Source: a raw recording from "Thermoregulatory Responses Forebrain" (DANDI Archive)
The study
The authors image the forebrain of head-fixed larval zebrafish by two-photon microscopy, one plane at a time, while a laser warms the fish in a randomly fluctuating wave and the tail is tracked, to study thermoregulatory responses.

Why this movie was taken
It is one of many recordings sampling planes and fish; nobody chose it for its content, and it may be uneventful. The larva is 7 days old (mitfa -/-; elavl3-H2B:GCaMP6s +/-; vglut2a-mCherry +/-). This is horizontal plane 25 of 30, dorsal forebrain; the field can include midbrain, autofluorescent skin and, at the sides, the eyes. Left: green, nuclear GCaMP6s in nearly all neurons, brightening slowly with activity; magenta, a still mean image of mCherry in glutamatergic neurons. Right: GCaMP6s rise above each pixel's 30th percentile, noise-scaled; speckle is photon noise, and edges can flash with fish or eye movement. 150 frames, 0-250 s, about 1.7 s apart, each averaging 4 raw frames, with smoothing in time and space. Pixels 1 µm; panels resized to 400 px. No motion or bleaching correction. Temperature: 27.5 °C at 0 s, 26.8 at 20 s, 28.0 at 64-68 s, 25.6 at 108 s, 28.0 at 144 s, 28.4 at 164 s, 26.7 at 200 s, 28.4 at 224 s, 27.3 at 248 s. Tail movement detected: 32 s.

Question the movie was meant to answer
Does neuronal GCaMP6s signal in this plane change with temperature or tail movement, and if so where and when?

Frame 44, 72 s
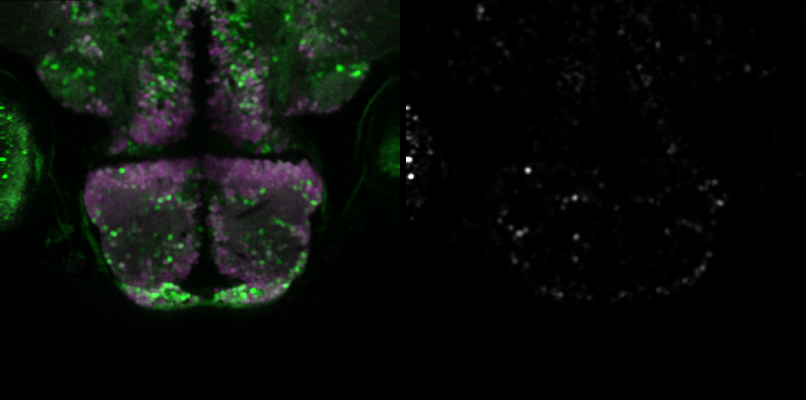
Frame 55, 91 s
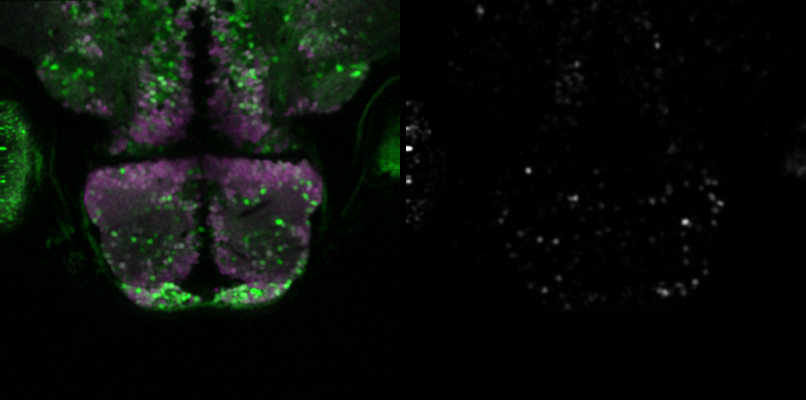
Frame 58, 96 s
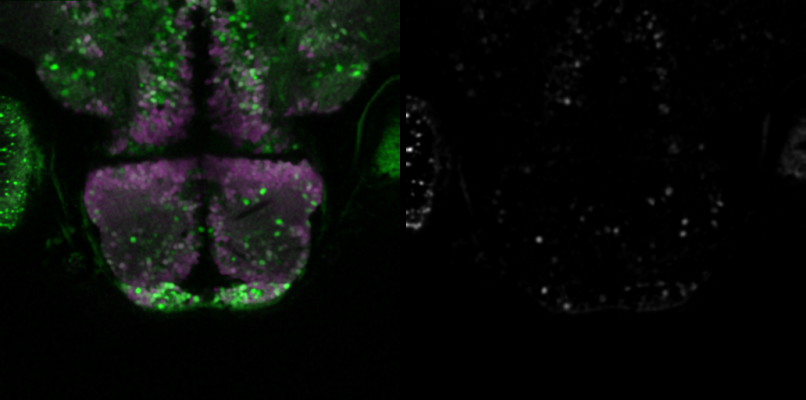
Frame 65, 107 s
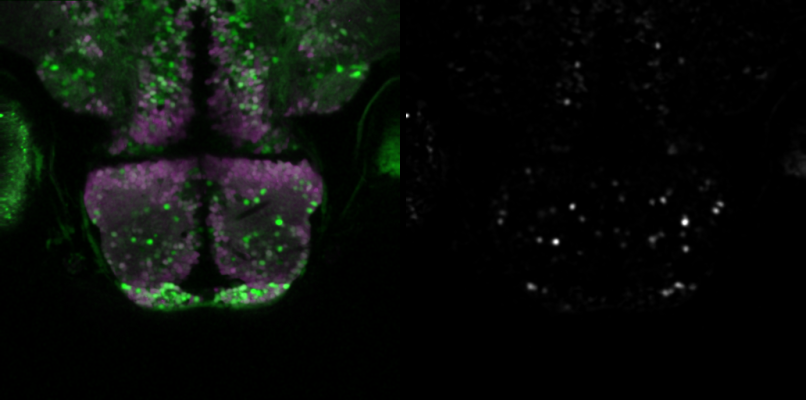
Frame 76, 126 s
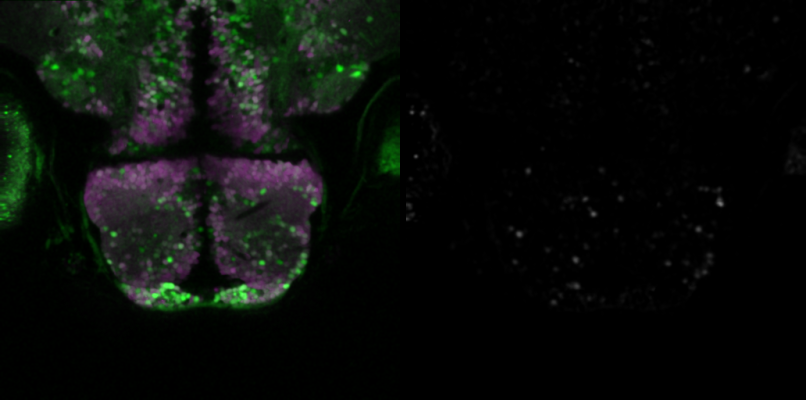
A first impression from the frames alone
Sparse telencephalic neurons seem to report falling temperature, not cold. About ten nuclei in both lobes brighten together at 91 s and again at 99-111 s as the fish cools to 25.6 °C, then go silent by 117-119 s while it is still at about 26.1 °C. The lateral nucleus also lights at 154 s in a dip to only 27.4 °C, warmer than the level at which it is silent at 117-122 s. Firing in a warm dip and silence in maintained cold is hard to explain by absolute temperature. Most published larval zebrafish thermosensory work that I know of stresses heat, so a forebrain cooling-rate signal would be of interest. Rapid adaptation to cold would look the same here.

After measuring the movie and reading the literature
Forebrain neurons signal cooling, as already published
In one larval zebrafish, 14 of 180 measured forebrain cell nuclei brighten as the fish cools and fade while it stays cold, a kind of cell that the team behind these recordings has already reported.

A fish that steers by temperature gains from neurons that say 'it is getting colder', which is not the same message as 'it is cold'. The first reader thought sparse telencephalic neurons give the first message. In this fish the pixels agree, with limits: no held cold step, controlled ramp or calcium-insensitive label exists here, so adaptation and cause are untested.

Fourteen of 180 telencephalic nuclei, in both lobes, follow the pattern. All are bright at 91 s as the fish cools, all drop below a third of their 99-111 s peak by 117-122 s near 26.0 C, and 13 of 14 are brighter in the warmer 154 s dip than in held cold. The lateral nucleus rises threefold and repeats in later dips. These nuclei were picked by their fit, so I also ran a fairer test: of 25 nuclei fitting cold or cooling in the first half, 19 followed cooling better in the unseen second half, median r 0.62 against 0.18. The pattern at the named frames alone is weak evidence, since shifted traces reach 17 nuclei against 22, and comparison at matched temperature gives small differences.

Optical causes are unlikely. Drift is about a pixel, surrounding tissue hardly changes, nearby nuclei report warming, and the fish swam only at 32 s. Averaging blurs timing but cannot tie brightness to cooling.

Cooling-fitting telencephalic nuclei exceed chance in 5 of 5 other fish, barely in one. That these are cooling rather than cold cells is clear in only one of those five; elsewhere the test is weak or undecided, and one fish has some cold-fitting nuclei. Over the whole field, two of the five do not beat the null. A true derivative and a rapidly adapting cold response cannot be separated: adaptation wins in 8 of 14 nuclei here and 2 of 15 in another fish.

The finding is not new. The paper from this dataset, PMC10310322, clusters temperature receptive fields over 25 fish and reports a forebrain-enriched cluster responding to cooling. Its legend calls this the decreasing first derivative and separates it from absolute-cold neurons found mostly in mid- and hindbrain. The only possible remainder is two nuclei that fire almost only in deep drops, seen in three or four events in one fish. This movie is a clear single-cell example of a published class.

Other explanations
1. Absolute cold sensing, about 0.05 for these 14: against, 13 of 14 brighter at 27.4 C in a dip than at 26.0 C held. For: 6 of 25 held-out nuclei prefer cold, (233,277) fits both about equally, and fish 483 has 3 cold-fitting telencephalic nuclei (null max 1). Both kinds may coexist. 
2. True derivative versus rapid adaptation to cold: cannot be told apart, see above; both are versions of the favoured reading. 
3. Cooling gated by coldness, for the deep-drop cells (238,246) and (241,149): fits in sample (r 0.90, 0.93), cross-validated R2 negative; undecided. 
4. Motion, focus or thermal change in GCaMP brightness, about 0.02: against, sub-pixel drift, small annulus change, dF/F up to 5.7, warming-tuned nuclei nearby (6 of 142, null max 3). A still-label movie would be needed to exclude slight focus change; mCherry here is a single mean image. 
5. Chance, about 0.02: shift nulls and five other fish. 
6. Swimming: one bout at 32 s only; eye movements were not measured.

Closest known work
PMC10310322 (opened): same dataset, same class, forebrain-enriched neurons encoding decreasing temperature, separate from absolute-cold neurons. Differs: population receptive fields over 25 fish with 10 s history, not named nuclei in one plane. Left as new: at most the two deep-drop nuclei, not described in the passages read, and possibly within its nonlinear dorsal telencephalic class. Haesemeyer et al. 2018 and 2019: not opened, known only as cited there (rate-of-change neurons; integrating neurons). PMC11471146 (opening text only, not opened): telencephalic alarm-cue response after thermal rearing, not temperature coding.

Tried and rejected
Results against or weak: fixed-kernel regression found only 3 nuclei at r>0.5 to cooling (null max 2), and 8 for cold (null max 7). Frame-pattern null reached 17 against 22. Matched-temperature means, cooling vs not: 0.36 vs 0.20 at 25.8-26.4 C (5 and 7 frames), 0.36 vs 0.29 at 26.5-27.0, 0.18 vs 0.17 at 27.0-27.5, blurred by slow calcium decay but weak. Held-out cooling preference is absent in 486 (median r -0.05 vs 0.01) and 485 (0.20 vs 0.23). In 483, of 5 chosen on cold only 1 prefers cooling. A check failed and was rerun as 18. My first draft said adaptation beats derivative in most cells; equal-sized grids do not support that generally, so it is withdrawn, as is a description of the two deep-drop cells as mirror-placed. Strongly negative cross-validated values for cold come from extrapolation and are not effect sizes. Other searches found nothing closer.
Could processing have made it? Single plane, no projection. Averaging 4 raw frames plus 1-2-1 smoothing blurs over a few seconds and can delay or round a response but cannot place events on cooling phases. Traces came from the green panel with gamma undone, not from the percentile-subtracted panel. Clipping flattens peaks. The 250 s excerpt limits the number of dips, and temperature is known only every 4 s to 0.1 C, then interpolated.

